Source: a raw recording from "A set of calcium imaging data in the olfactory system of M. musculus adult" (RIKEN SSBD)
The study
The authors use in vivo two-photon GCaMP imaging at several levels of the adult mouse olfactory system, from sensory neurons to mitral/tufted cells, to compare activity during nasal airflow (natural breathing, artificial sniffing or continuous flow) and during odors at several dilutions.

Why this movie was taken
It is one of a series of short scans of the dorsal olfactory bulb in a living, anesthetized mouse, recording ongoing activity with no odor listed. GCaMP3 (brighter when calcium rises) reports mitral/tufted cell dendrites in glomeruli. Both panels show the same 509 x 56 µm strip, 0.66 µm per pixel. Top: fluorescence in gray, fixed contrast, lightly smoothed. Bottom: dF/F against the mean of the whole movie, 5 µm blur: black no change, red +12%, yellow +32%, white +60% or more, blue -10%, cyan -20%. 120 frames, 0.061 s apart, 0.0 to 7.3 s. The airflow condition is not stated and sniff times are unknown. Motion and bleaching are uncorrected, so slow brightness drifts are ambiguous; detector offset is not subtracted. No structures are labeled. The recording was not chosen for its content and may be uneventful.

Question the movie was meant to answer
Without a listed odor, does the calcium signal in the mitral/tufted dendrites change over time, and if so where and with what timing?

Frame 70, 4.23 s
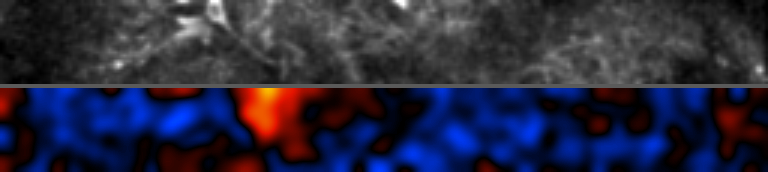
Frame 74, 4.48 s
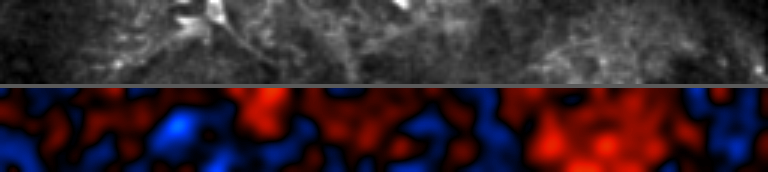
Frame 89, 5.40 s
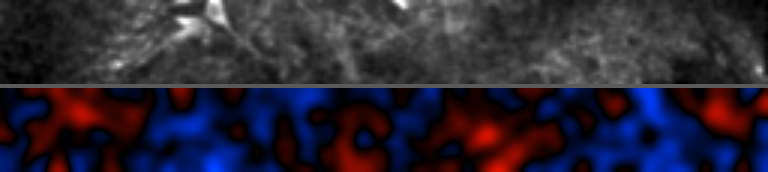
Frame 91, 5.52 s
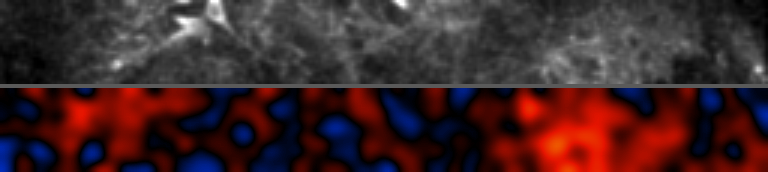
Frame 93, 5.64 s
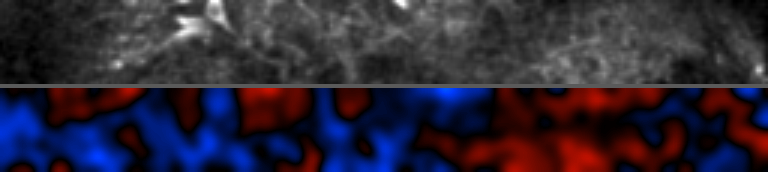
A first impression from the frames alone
A small branching set of tufts bursts to nearly 30% and fires again in the same place. Frames: the area is near average at 4.17 s and peaks at about 29% in the next frame (4.23 s), about 35 µm wide and following short branches. It remains raised, then brightens again at 4.54, near 5.15 and at 5.58 s, while most of the strip does not share the first onset. Known: GCaMP3 rises faster than it falls, and external tufted cells burst spontaneously. Inference: repeated firing of a few tuft branches or part of one glomerulus, smaller than the broad territories. This is the event least easily explained by movement.

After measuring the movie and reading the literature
A small dendrite patch lights up without odor
Once in a 7-second recording from an anesthetized mouse with no odor listed, a patch of smell-center dendrites about 36 µm wide brightened by about a quarter within 61 milliseconds and then faded unevenly; weaker rises followed there, but return to the same place was not clearly beyond what other patches show.

What fails or cannot be tested comes first. Whether the later rises are the same branches firing again is not established: when control patches also choose their best return times, 52 of 2,435 recur as well as this one, and 4 of 18 in this movie among those with a strong step. No airflow trace, full-glomerulus view or receptor block exists, so cause and spatial scale are untested. The source paper could not be read.

What is seen is one abrupt event in one of three testable strips. At 4.23 s a patch beside the bright cell's thin branch, about 36 µm wide and cut by the strip edge, went from +2% to +23% in one 61 ms frame and fell unevenly over about half a second, while the rest of the strip was slightly below average. Its one-frame jump of 21% exceeds every sampled control patch in three strips (largest 13.7%). Fast rise with slower fall is what a calcium indicator gives when dendrites fire briefly.

Processing is unlikely to have produced it. Dividing by the movie mean slightly lowers the event (23% rather than 25%); the display gamma lowers it too (about 20%); no pixel in the box is clipped. The blur rounds its outline, so branch shape should not be read from the color panel, and the strip crop hides its true size. Image shift at onset was 0.2 µm, predicting 2% or less; nearby soma and branch stayed flat. A very local depth change remains possible.

Four weaker rises followed at 4.54, 4.97, 5.15 and 5.58 s (9 to 18%). The first is clear; the others are modest beside the patch's ordinary fluctuation. Three fall near peaks of the right-hand glomerulus, in a strip that carries a 2.85 Hz rhythm, but phase locking did not beat a shift null and one fell in its trough. Shared rhythm, ordinary fluctuation and repeat firing all remain.

Neither usable other strip had so abrupt a jump with several returns, but one (movie 51, frame 90) had slower local steps of 18-22%, so transients of this size are not peculiar to this recording.

The nearest paper opened, PMC8059884, already shows spontaneous calcium transients in mitral/tufted glomeruli without odor; sniff-locked baseline activity (PMC7378796) and differing sister tufted cells (PMC6597857) are also known. What is left is a single further example, with an open question about whether only part of a glomerulus took part.

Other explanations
1) Lateral movement, about 2%. Against: 0.2 µm shift, 2% or less predicted change. For: weak whole-movie correlation with vertical shift (r -0.29 to -0.44).
2) Very local depth change, about 5%. Against: flat neighbours, one-frame step with gradual decay. It cannot be measured in one plane, and the near soma lies outside the patch.
3) Detector or line noise, about 1%. Against: lasts several frames over 13 rows.
4) Later rises are shared rhythm or ordinary patch fluctuation, about 45%. For: controls with freely chosen times recur as well in 30 of 734 (4 of 18 with strong steps); the strip has a 2.85 Hz rhythm and in frames 73-95 the patch correlates 0.62 with the right glomerulus at one-frame lag; 3 of 4 rises fall at or near its peaks. Against: phase locking is not above a shift null (0.75 vs null median 0.79), and the 4.97 s rise falls in its trough.
5) Part of a whole-glomerulus response outside the strip, about 50%, compatible with the main explanation. For: brightest at the cut edge.
6) The adjacent bright cell fired, about 5%. Against: no rise in its soma or thin branch.

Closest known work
Papers marked opened were read as passages, not in full.
PMC8059884 (opened), nearest: in vivo mouse mitral/tufted glomeruli show spontaneously occurring calcium transients without odor, largely matched by glutamate transients. Same: odor-free transients in MT dendrites. Differs: glomerulus-level regions, other indicators. Left as new: only one more example, in a small edge patch; its sub-glomerular nature and repeats are unproven.
PMC7378796 (opened): mitral and tufted cells lock to sniffing without odor; cycle averages.
PMC6597857 (opened): sister tufted cells of one glomerulus differ in timing; 22 of 231 superficial tufted cells respond to clean-air inhalation.
PMC3610170 (opened): sniff-linked GCaMP2 signals in clean air.
PMC3578271 (opened): a contrast; no spontaneous glomerular neuropil transients except with deep breaths (bolus dye). A deep breath is a possible trigger here.
PMC6096045 (opened): external tufted cells confined to one glomerulus, with bursting spikes, in slices.
PMC13116878 (opened): stable glomerulus-specific basal activity, reduced by anesthesia.
PMC6793566 and PMC2394498 (not open): titles only, external tufted theta bursting and synchrony.

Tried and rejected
Same-place recurrence with fixed lags looked strong (0 of 256 controls), but the event's times had been picked; with freely chosen times for controls it weakened to 52 of 2,435, and the earlier claim is withdrawn. Controls overlap in space and time, so these fractions are not independent p-values. Sniff locking: raw correlation 0.62, phase locking not above null, and the band filter is affected by the onset step. Intrinsic rhythm: five peaks with gaps of 0.31, 0.43, 0.18, 0.43 s are too few to fit. First motion run failed on a library argument, replaced with a positive control. Frame-2 footprint failed on an edge-noise pixel. Largest jump in movie 51 (frame 120) is in dark tissue, treated as noise.

